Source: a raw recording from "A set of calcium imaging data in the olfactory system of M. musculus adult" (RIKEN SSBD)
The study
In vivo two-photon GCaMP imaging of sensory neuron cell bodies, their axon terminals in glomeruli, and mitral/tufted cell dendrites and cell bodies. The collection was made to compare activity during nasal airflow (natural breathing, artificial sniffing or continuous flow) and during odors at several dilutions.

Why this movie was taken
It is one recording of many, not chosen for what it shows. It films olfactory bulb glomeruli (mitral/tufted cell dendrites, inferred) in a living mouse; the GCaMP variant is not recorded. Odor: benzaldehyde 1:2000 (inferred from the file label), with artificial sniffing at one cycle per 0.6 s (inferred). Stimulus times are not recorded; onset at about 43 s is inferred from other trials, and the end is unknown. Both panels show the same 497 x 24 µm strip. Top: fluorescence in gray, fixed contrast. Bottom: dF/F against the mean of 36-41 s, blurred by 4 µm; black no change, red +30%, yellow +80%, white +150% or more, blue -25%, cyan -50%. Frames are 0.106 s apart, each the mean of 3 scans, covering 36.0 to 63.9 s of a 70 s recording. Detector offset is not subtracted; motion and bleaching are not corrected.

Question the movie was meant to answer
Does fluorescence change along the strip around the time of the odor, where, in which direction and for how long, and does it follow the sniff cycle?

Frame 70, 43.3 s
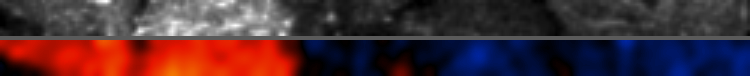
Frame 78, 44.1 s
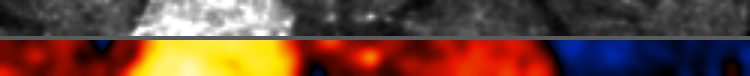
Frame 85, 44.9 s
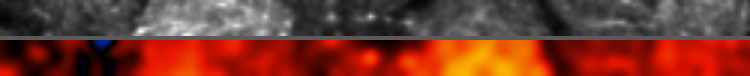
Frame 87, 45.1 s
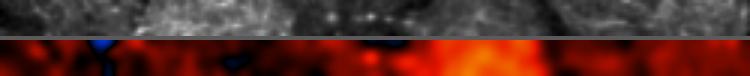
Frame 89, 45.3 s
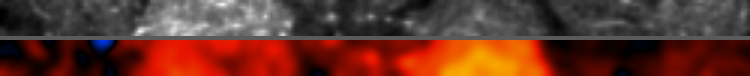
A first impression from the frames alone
Tuft switches from about +100% to lasting suppression and loses its sniff rhythm. Seen: GCaMP reaches about 95-100% by 43.5 s, steps down with each sniff, crosses baseline near 46.5 s and settles at -25 to -31% until the movie ends. The sniff ripple is under half its resting size by 50.9 s and gone after about 55.3 s. Known: inhibition of mitral/tufted cells during and after odor is common, and periglomerular GABA can act on sensory terminals. Inference: losing level and rhythm together, long after strong activation, suggests lost sensory input (presynaptic inhibition, or sensory neurons silenced by overstimulation) more than dendritic inhibition alone. Because the detector offset is not subtracted, the true fractional fall is probably larger, so this tuft may have held much tonic calcium at rest.

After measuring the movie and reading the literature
Odor silences two glomeruli's sniff rhythm beyond the odor
In one recording, the two patches of a mouse's smell centre that reacted earliest to a benzaldehyde odor then fell below their resting level and lost their visible sniff-by-sniff beat for several seconds after the odor apparently ended, while neighbouring patches kept beating; lost input from the nose is a likely but untested cause.

What could not be tested comes first: there is one odor trial, no blank, no view of sensory terminals and no drug. The observation is solid within this movie; its cause is not shown.

At rest the glomeruli beat with the 0.60 s artificial sniff, as expected, since airflow drives sensory neurons. At about 43.3 s benzaldehyde arrives. Two glomeruli respond first, the bright one the reader chose and a dim one to its left; the rest follow 0.2 to 1 s later.

The reader described the bright glomerulus correctly. It doubles, steps down sniff by sniff, crosses rest near 46 s and settles at about -30% dF/F. Its ripple falls from 0.030 to 0.011 during odor, then to noise. A planted rhythm of 10% of rest would have been recovered. There is no image shift, and the right-hand glomeruli keep beating. Small blocks without drawn regions give the same result: all 12 earliest blocks lose rhythm, and most of the 18 later ones keep it. These blocks amount to only two glomeruli, both on the left.

Three details were missed. The dim left glomerulus loses its rhythm sooner, by about 45 s, and regains some from about 61.5 s. The ripple left in the bright one during odor is shifted in phase and ends in a step near 55.3 s. The right-hand glomeruli return to resting phase then, from which I infer odor end. The silence outlasts that by about 6 s and more than 8 s.

In the airflow movie of the same strip neither glomerulus loses its rhythm.

I favour lost sensory input, at about even odds. Repeated odor or air puffs silence OMP-null sensory neurons, though cells with OMP resist; habituation has been placed in the periphery; and mitral/tufted suppression usually accompanies less glutamate. Against it, the weaker response lost rhythm faster, and suppression is very rare in glomeruli with excitatory glutamate. Inhibition within the bulb remains a strong rival. If the indicator's floor lies close to the late level, it could hide a remaining ripple, so level and rhythm are not independent clues.

The record has no paper. The probable source, Iwata 2017, and Lecoq 2009 could not be read. Adaptation and silencing are known; an odor erasing visible airflow rhythm in particular glomeruli for seconds afterwards is what I did not find. Repeated trials imaging terminals and tufts together would decide.

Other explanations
1. Inhibition within the bulb (periglomerular or lateral GABA, presynaptic GABA-B/D2). About 33%. For: suppression grows with excitation in mitral/tufted glomeruli, sensitive glomeruli are the most non-monotonic, and benzaldehyde is among the odors tested. G2 stays raised (about +30%) after odor and could drive lasting lateral inhibition. Against: it must outlast inferred odor end by over 8 s in G1 while neighbours still cycle. Test (terminal imaging, blockers) cannot be run here.

2. Intrinsic mitral/tufted silencing (after-hyperpolarisation, dendritic depolarisation block). About 8%. Against: the weaker left response lost rhythm faster.

3. GCaMP floor. Not a full rival for the level fall, but it may explain the complete ripple loss. If indicator floor plus background is 0.10 of the 0.176 late level, an unchanged fractional calcium swing predicts 0.34 of the resting ripple, far above that seen; at 0.15-0.17 it predicts 0.15-0.04, close to that seen. The floor is unknown, so 'calcium rhythm abolished' is not proved. Dim G2 (0.09 at rest) shows ripple, which shows dimness alone does not hide it.

4. Drift, focus, bleaching, pump failure or odor-changed airflow. Below 4% as whole cause. Against: zero shift, right side keeps rhythm, left recovers. The airflow trial's decline in G1 (about 12% dF/F) shows a minor part of the fall may be general.

5. Direct receptor inhibition by the odorant. About 5%. Against: strong excitation comes first.

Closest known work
Nearest opened: PMC7198493. Same: sensory neurons fall silent after burst firing to repeated odor, and mechanical puffs also silence them. Differs: OMP-knockout cells, epithelium and nerve recordings, no glomerular imaging; heterozygotes resisted. Left as possibly new: a glomerulus-specific, seconds-long loss of visible airflow rhythm after odor, with adjacent glomeruli still beating, in 2 regions of one trial.

PMC4585128 (opened): glomerular GCaMP response reduced after 30 s odor, placed in the periphery. Differs: later test odors over minutes; no loss of sniff rhythm in the passages read.

PMC8059884 (opened): mitral/tufted calcium suppression usually matches reduced glutamate; adaptation discussed. Differs: short odors, suppression scored to 0.5 s after odor, very rarely in excited glomeruli.

PMC11908152 (opened): suppression growing with excitation. Differs: awake concentration series explained by bulb inhibition; no rhythm analysis in the passages read.

PMC13116878 (opened): resting glomerular calcium depends on airflow-driven sensory spiking. Differs: no odor silencing in the passages read.

PMC7378796 (opened): sniff-locking without odor described. Differs: not abolished.

Lecoq 2009, PMC6666444 (not open) and Patterson 2013, PMC3761593 (not open): probably close, unread.

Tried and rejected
- Drift or focus: zero shift, stable right-side texture.
- Pump failure: right glomeruli keep amplitude and return to resting phase.
- Global bleaching: left recovers, G2 stays raised.
- Residual ripple as spill: confined to the G1 outline, about 125 degrees from the right glomeruli.
- Averaging over hand-drawn regions hiding opposed phases: rejected as the cause, single 25 px blocks show the same loss, and total fast fluctuation in G1, which needs no assumed frequency, falls from 0.0259 to 0.0022.
- Excerpting: the movie runs to 63.9 of 70 s, so G1's recovery may be cut off; it cannot create the loss. The 3-scan mean (0.106 s) is well below the 0.6 s cycle and acts equally on all regions.
- 'Only the brightest glomerulus': rejected.
- 'Resting rhythm fading gradually': rejected, phase differs and it ends in a step near 55.3 s.
- Scaling with response size: not supported.
- My first wording 'at least 95% lost': softened to about 90-95% or more after the injection test.
- Indicator floor as explanation of ripple loss: not rejected.

